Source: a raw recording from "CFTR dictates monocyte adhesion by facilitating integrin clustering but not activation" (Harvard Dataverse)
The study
CFTR is the protein mutated in cystic fibrosis. The authors ask how it bears on monocyte adhesion and on integrins, the adhesion receptors. The flow-chamber recordings cover three experiment days, with or without the chemokine CCL2 and with 0, 10 or 50 µM CFTR inhibitor.

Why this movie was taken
It is one of many fields recorded to compare these conditions, and was not chosen for what it shows. Here there is 10 µM CFTR inhibitor (compound and timing not recorded) and no CCL2 (inferred from the folder label). The paper describes a chamber coated with P-selectin and ICAM-1. The monocytes' source, shear stress and time since perfusion began are unknown. Single panel, transmitted light with DIC-like relief; no fluorescence, so integrins cannot be seen. Dark bands at top and bottom appear to be channel walls. Flow runs right to left (inferred). 512 × 512 pixels, about 0.97 µm per pixel (inferred); 30 raw frames, 0.1 s apart (inferred), 0 to 2.9 s, without registration. 'Adherence' names the assay, not each cell's behaviour. Such a short clip cannot show slow changes, and cell density differs between fields.

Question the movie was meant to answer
How do monocytes treated with CFTR inhibitor, without CCL2, behave on the coated surface under flow?

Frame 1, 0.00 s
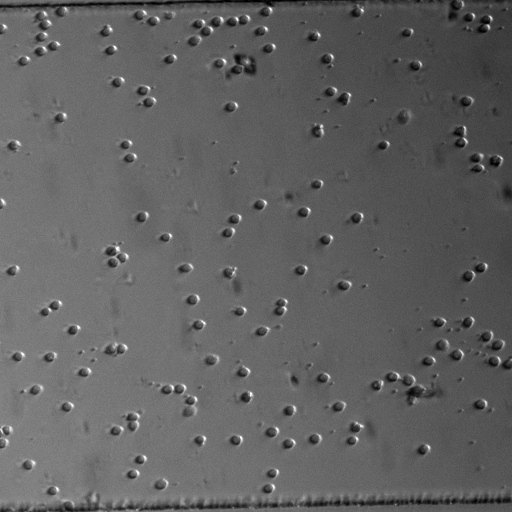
Monocytes are being carried by flow through a chamber that stands in for an inflamed vessel wall, and roughly 130 of them are at or near its coated floor. In such assays, P-selectin catches PSGL-1 on the cell's microvilli through bonds that form and break quickly, so a cell rolls slowly instead of being swept away. ICAM-1 binds β2 integrins such as LFA-1, but holds a cell firmly only once those integrins are activated, normally by a chemokine such as CCL2. With no CCL2 here, the baseline expectation is rolling with limited arrest; the experiment asks whether 10 µM CFTR inhibitor alters that balance, which only comparison with the untreated condition can settle.

At this moment nearly all the cells are compact and round, about 10–12 µm across, with no broad lamellipodia, so they have not visibly spread or begun crawling. Most share one sharp focal plane, which suggests they lie on or close to the floor; a few blurred ones probably sit at another height. Some form pairs or short groups, perhaps because bound cells help capture others, and several carry small particles that could be platelets or debris. A single frame cannot separate rolling, arrested and freely flowing cells; their displacement over the next seconds will.

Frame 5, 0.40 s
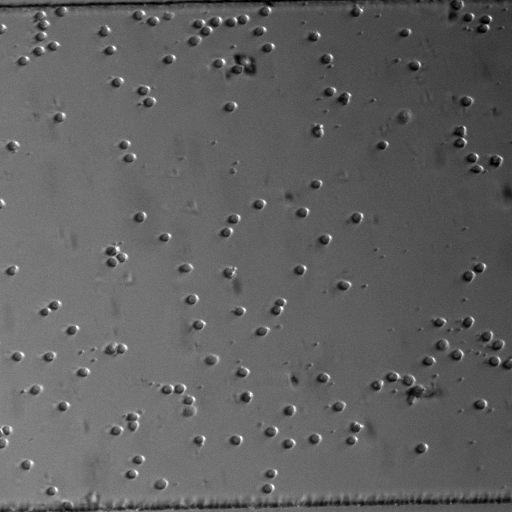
The monocytes already divide into slow rollers and cells that hold still. Over 0.4 s many shift about 1 µm downstream, and a few reach 3–4 µm (up to roughly 10 µm/s), while others, including several carrying particles, do not measurably move. Particles on the floor also stay put, so this is cell motion rather than stage drift. Unbound cells near the floor would normally travel far faster under typical assay shear, so the moving cells are probably being braked by P-selectin–PSGL-1 bonds that break at the rear as new ones form in front.

Close neighbours behave differently: in one touching pair near mid-channel, one monocyte moves about 3 µm and its partner only about 1 µm, and in a close pair at the upstream end the split is about 4 µm against 1 µm. Since both members of a pair feel similar flow, local differences in bond number or lifetime are a likely cause, though contact between them could contribute. The still cells may be integrin-arrested on ICAM-1, but 0.4 s cannot distinguish that from a pause between selectin steps.

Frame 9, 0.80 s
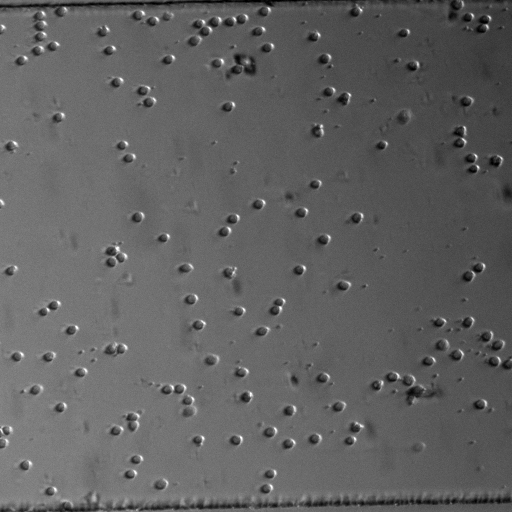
One monocyte near the lower wall now loses its hold on the floor and is swept away. It creeps only about 1 µm between 0.40 and 0.70 s and is still sharp, but at 0.80 s it leaves just a faint image at its place, with a streak running more than 100 µm downstream. It therefore broke free early in that single exposure and was already travelling at more than 1 mm/s. The simplest reading is that its last load-bearing P-selectin–PSGL-1 bonds broke before new ones formed, with no lasting tether. A faint streak crossing mid-channel at 0.60–0.70 s, at 3 mm/s or more, is probably a monocyte that never touched the floor, and sets the scale of braking on the bound cells.

Elsewhere, the faster rollers advance about 3 µm (7–8 µm/s) and many others only about 1 µm. The group near the upstream end toward the lower wall, and several particle-bearing monocytes, again do not measurably move. Holding through a second 0.4 s makes a brief selectin pause somewhat less likely for them, but does not establish integrin arrest: none has visibly spread.

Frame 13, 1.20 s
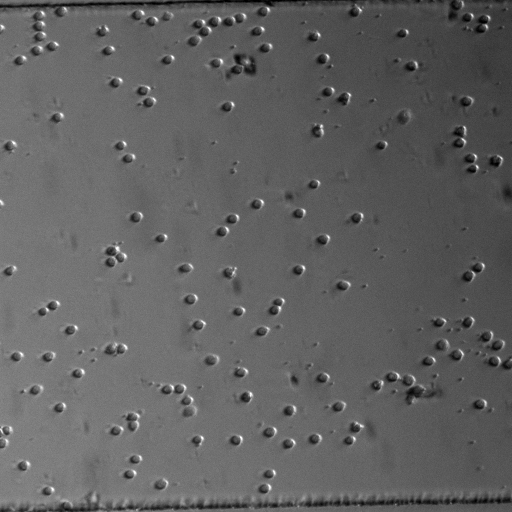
The monocyte freed near the lower wall is now carried out of the field without being caught again. Only a streak marks it at 0.90 s, advancing close to 200 µm in 0.1 s, and by about 1.00 s the streak reaches the downstream edge. That speed, nearly 2 mm/s, rules out a load-bearing tether and is several hundred times the pace of its rolling neighbours, a direct measure of how strongly bonds brake the cells that remain.

Those cells show no comparable release. The fastest rollers advance about 2–3 µm (roughly 5–7 µm/s), including one close to the lower wall, while many move 1 µm or less. Two near neighbours in mid-channel again part company, one moving about 2 µm and the other barely at all, as expected if each depends on its own small set of P-selectin bonds. The upstream group still holds after 1.2 s, yet stays round, so integrin arrest remains possible but unproven.

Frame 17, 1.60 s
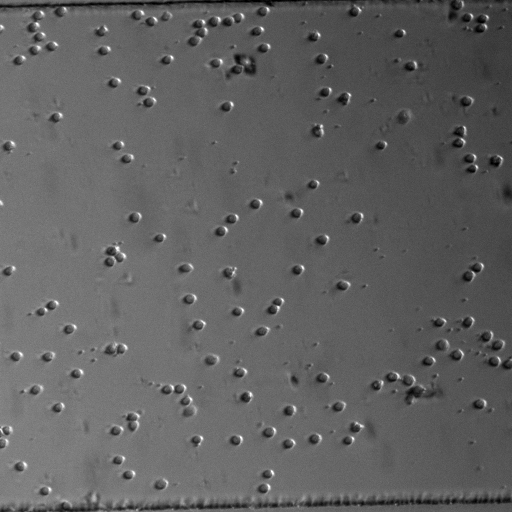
One monocyte near the lower wall lets go of the floor and is caught again almost at once. It creeps less than 1 µm up to 1.30 s and is smeared along the flow at 1.40 s, so much of the jump fell within that exposure. By 1.50 s it is sharp again about 14 µm downstream, then slows to about 1 µm in the next 0.1 s. The jump averages at least 70 µm/s, against about 1 µm of movement in 0.4 s for its close neighbour. Its P-selectin–PSGL-1 bonds probably failed together and new ones formed within about a cell diameter. A tether stretching and then catching it could look similar. Unlike the earlier cell that was lost, this one stayed close enough to the floor to rebind.

Most other rollers keep creeping 1–3 µm. Two in the upper downstream region cover about 4–5 µm (10–14 µm/s), slightly faster than before. The upstream group holds through 1.6 s, still round, so firm arrest there is more plausible, though stable selectin binding is not excluded.

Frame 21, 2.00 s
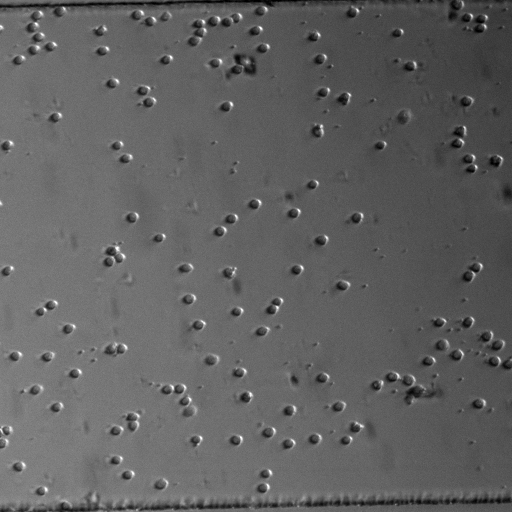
The monocytes settle back into slow rolling and holding, with no clear release or recapture during this interval. The fastest advance about 3–4 µm in 0.4 s (7–9 µm/s), including one in mid-channel and one beside the lower wall. The mid-channel roller moves in small increments, without an obvious stop or slip, as expected if several P-selectin–PSGL-1 bonds share the load and one breaking at the rear is soon replaced in front. At 0.1 s per frame, briefer bond-by-bond steps would be missed. Its nearest neighbour moves less than 1 µm, so bond support still appears to differ from cell to cell. Meanwhile the flow still delivers unbound cells: three faint streaks, two at 1.70 s and one at 2.00 s, cross at more than 3 mm/s. They are probably monocytes passing above the floor, and none is captured in view.

The upstream group and several particle-bearing monocytes have now held for 2 s. Two mid-channel cells look slightly drawn out along the flow, perhaps because shear pulls on an anchored body, though a naturally oval cell would look the same. One is fixed; the other has crept about 1.5 µm since the start, so an oval outline does not by itself mark arrest. None shows a spreading lamella, so integrin-mediated arrest remains plausible rather than demonstrated.

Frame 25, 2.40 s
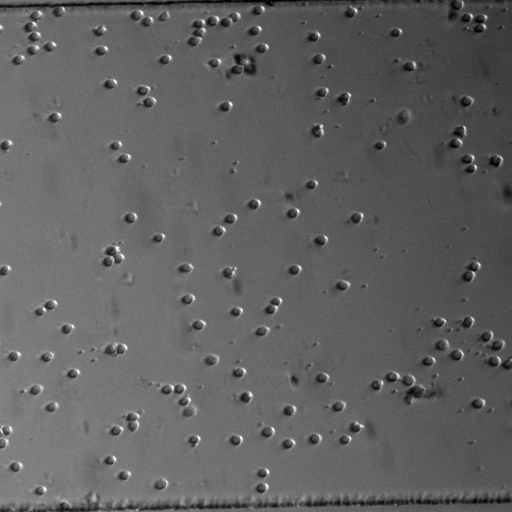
The monocyte that was caught again near the lower wall slips a second time, without letting go. It advances about 2 µm up to 2.20 s, slips a further 3–4 µm by 2.30 s (30–40 µm/s), then slows to about 1 µm; its total is 6–7 µm. That fits several load-bearing P-selectin–PSGL-1 bonds failing close together before new or surviving bonds take the load, and suggests that its hold has stayed weak since it rebound. In other work, breaking a single load-bearing tether made a neutrophil rolling on P-selectin jump forward in the same way [PMC4928115]. It stays sharper than in its 14 µm jump, so it probably kept near-continuous contact, although a very brief release would be missed.

Two monocytes nearby also lose braking, more gradually. One farther from the wall covers 4–5 µm, mostly after 2.20 s. The close neighbour on the wall side, steady until now, moves nearly 2 µm between 2.30 and 2.40 s. Both are still moving at 2.40 s, as if their support were weakening. Other rollers advance 1–4 µm.

The upstream group and one of the elongated mid-channel cells have not moved or changed shape since the start, strengthening the case for stable adhesion but not identifying integrins as its cause.

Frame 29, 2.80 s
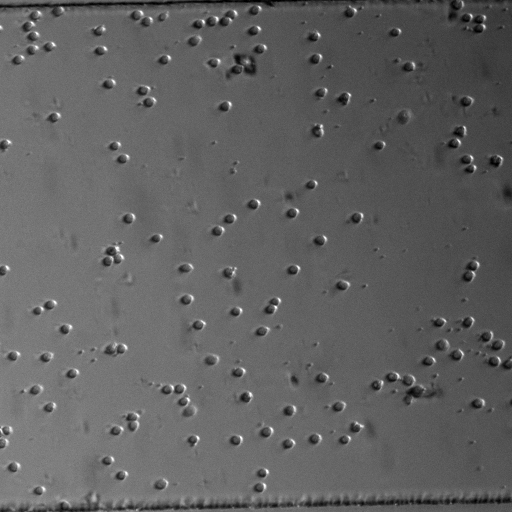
Another monocyte loses its hold completely, this time from the small cluster near the upper wall. It is sharp and touching its neighbours at 2.40 s. By 2.50 s only a faint remnant is left, with a streak running about 30 µm downstream, and at 2.60 s the streak lies farther along its flow line, its front some 120 µm beyond. The streak is the freed cell, blurred by motion, moving at about 1 mm/s, which again shows how strongly bonds brake the rollers. Its neighbour below stays put, so the failure was local, probably rupture of its last P-selectin–PSGL-1 bonds.

The rollers that slipped or sped up toward the downstream end regain support: each now advances only about 2–3 µm, and they end the interval slower than they began it, so their acceleration did not end in release. A roller close to the upper wall covers about 3 µm.

The upstream group and one elongated mid-channel cell still hold without spreading. Rolling, stable holding and occasional release thus coexist here; whether the inhibitor shifts their balance requires the untreated fields.

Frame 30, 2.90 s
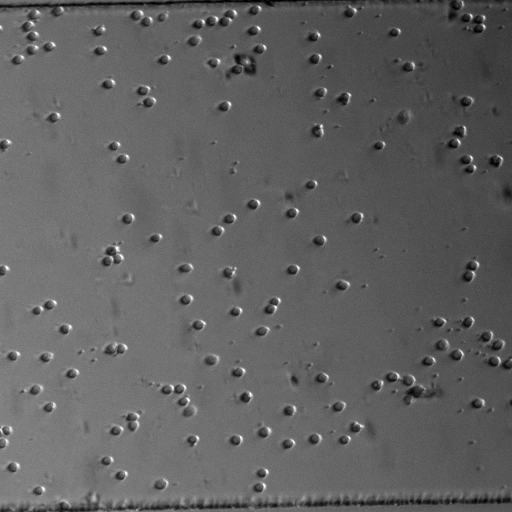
One roller toward the lower wall, in the middle of the channel's length, slips about 2 µm in 0.1 s (roughly 20 µm/s) while its neighbours barely move. It stays sharp and round, so it probably remains close to the floor, with one or a few load-bearing P-selectin–PSGL-1 bonds giving way while others, or replacements, keep braking it. The clip ends before showing whether it recovers or releases. A roller beside the upper wall also advances about 1–2 µm; most others move 0.5 µm or less, near the measurement limit.

Two blurred monocytes keep their positions. Free cells would have been carried well downstream, so these are probably held too, perhaps perched higher on neighbours or debris.

By 2.9 s the upstream group remains held and still unspread. The final frame does not reveal whether selectin or integrin bonds hold it, nor can this single field show an inhibitor effect.

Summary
Under flow, P-selectin on the floor probably brakes monocytes through PSGL-1 bonds that break at the rear and re-form in front, while ICAM-1 can hold cells whose β2 integrins are active. From 0 to 2.9 s, about 60% of the roughly 130 monocytes crept downstream, most by about 4–12 µm (1.5–4 µm/s). About 40% moved less than 1 µm, including the upstream group toward the lower wall. Cells that were not bound crossed the field at more than 3 mm/s.

Adhesion sometimes failed locally. One monocyte broke free at 0.80 s and left the field at nearly 2 mm/s by about 1.00 s. Another slipped about 14 µm between 1.30 and 1.50 s, was caught again, then slipped 3–4 µm more at 2.20–2.30 s but stayed attached, while two rollers near it sped up and slowed again. A third cell left its cluster near the upper wall at 2.50 s, at about 1 mm/s. All the holding cells stayed compact, without visible spreading. Neighbours often behaved differently, so braking seems to depend on each cell's own bonds.

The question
Partly. With 10 µM inhibitor and no CCL2, monocytes on this surface mostly roll slowly, while a substantial fraction hold still and a few release. Comparing 0.00 with 2.90 s separates rollers from holders. Release shows at 0.80–0.90 and 2.50–2.60 s, and recapture at 1.30–1.50 s.

The movie alone cannot show whether the inhibitor changed this balance. In two untreated fields of the same day, about 45% and 53% of cells moved less than 1 µm in 2.1 s, against 42% here and 23% in another treated field. That leans toward less holding, but the fields differ in density and vary too much to decide. In one field with inhibitor and CCL2 about 95% held. Nor can the movie show that integrins hold the stationary cells: in other work neutrophils adhered firmly to P-selectin alone, without chemokine [PMC5291781], and cross-linking PSGL-1 raised β2-integrin adhesion to ICAM-1 in HL-60 cells [PMC3849276]. When the holders first stopped, and whether they stay, are also unknown.

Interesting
1. Holding monocytes are concentrated in patches, notably the upstream group, whereas nearly nine in ten cells in the upper downstream region roll. Uneven coating, local flow or help from neighbours could explain this. Confidence is fairly high for the pattern and low for the cause. Imaging the coating, mapping flow with beads and repeating at several cell densities would test it.

2. Several particle-bearing monocytes hold throughout, but others roll, including one near the lower wall that moved about 7 µm. If the particles are platelets, their P-selectin or chemokines could alter adhesion; debris is equally possible. Confidence is low. CD41 staining, platelet depletion and blind scoring would test this.

3. The same monocyte near the lower wall slipped twice, over about 14 µm and then 3–4 µm, and slowed again each time. Bond clusters may fail together, with surviving bonds, tethers or rapid rebinding restoring the brake, and a cell that has just been caught again may have few bonds. I am confident about the slips and unsure of the mechanism. Faster imaging of contacts and tethers, with varied P-selectin density or PSGL-1 blockade, would distinguish these.

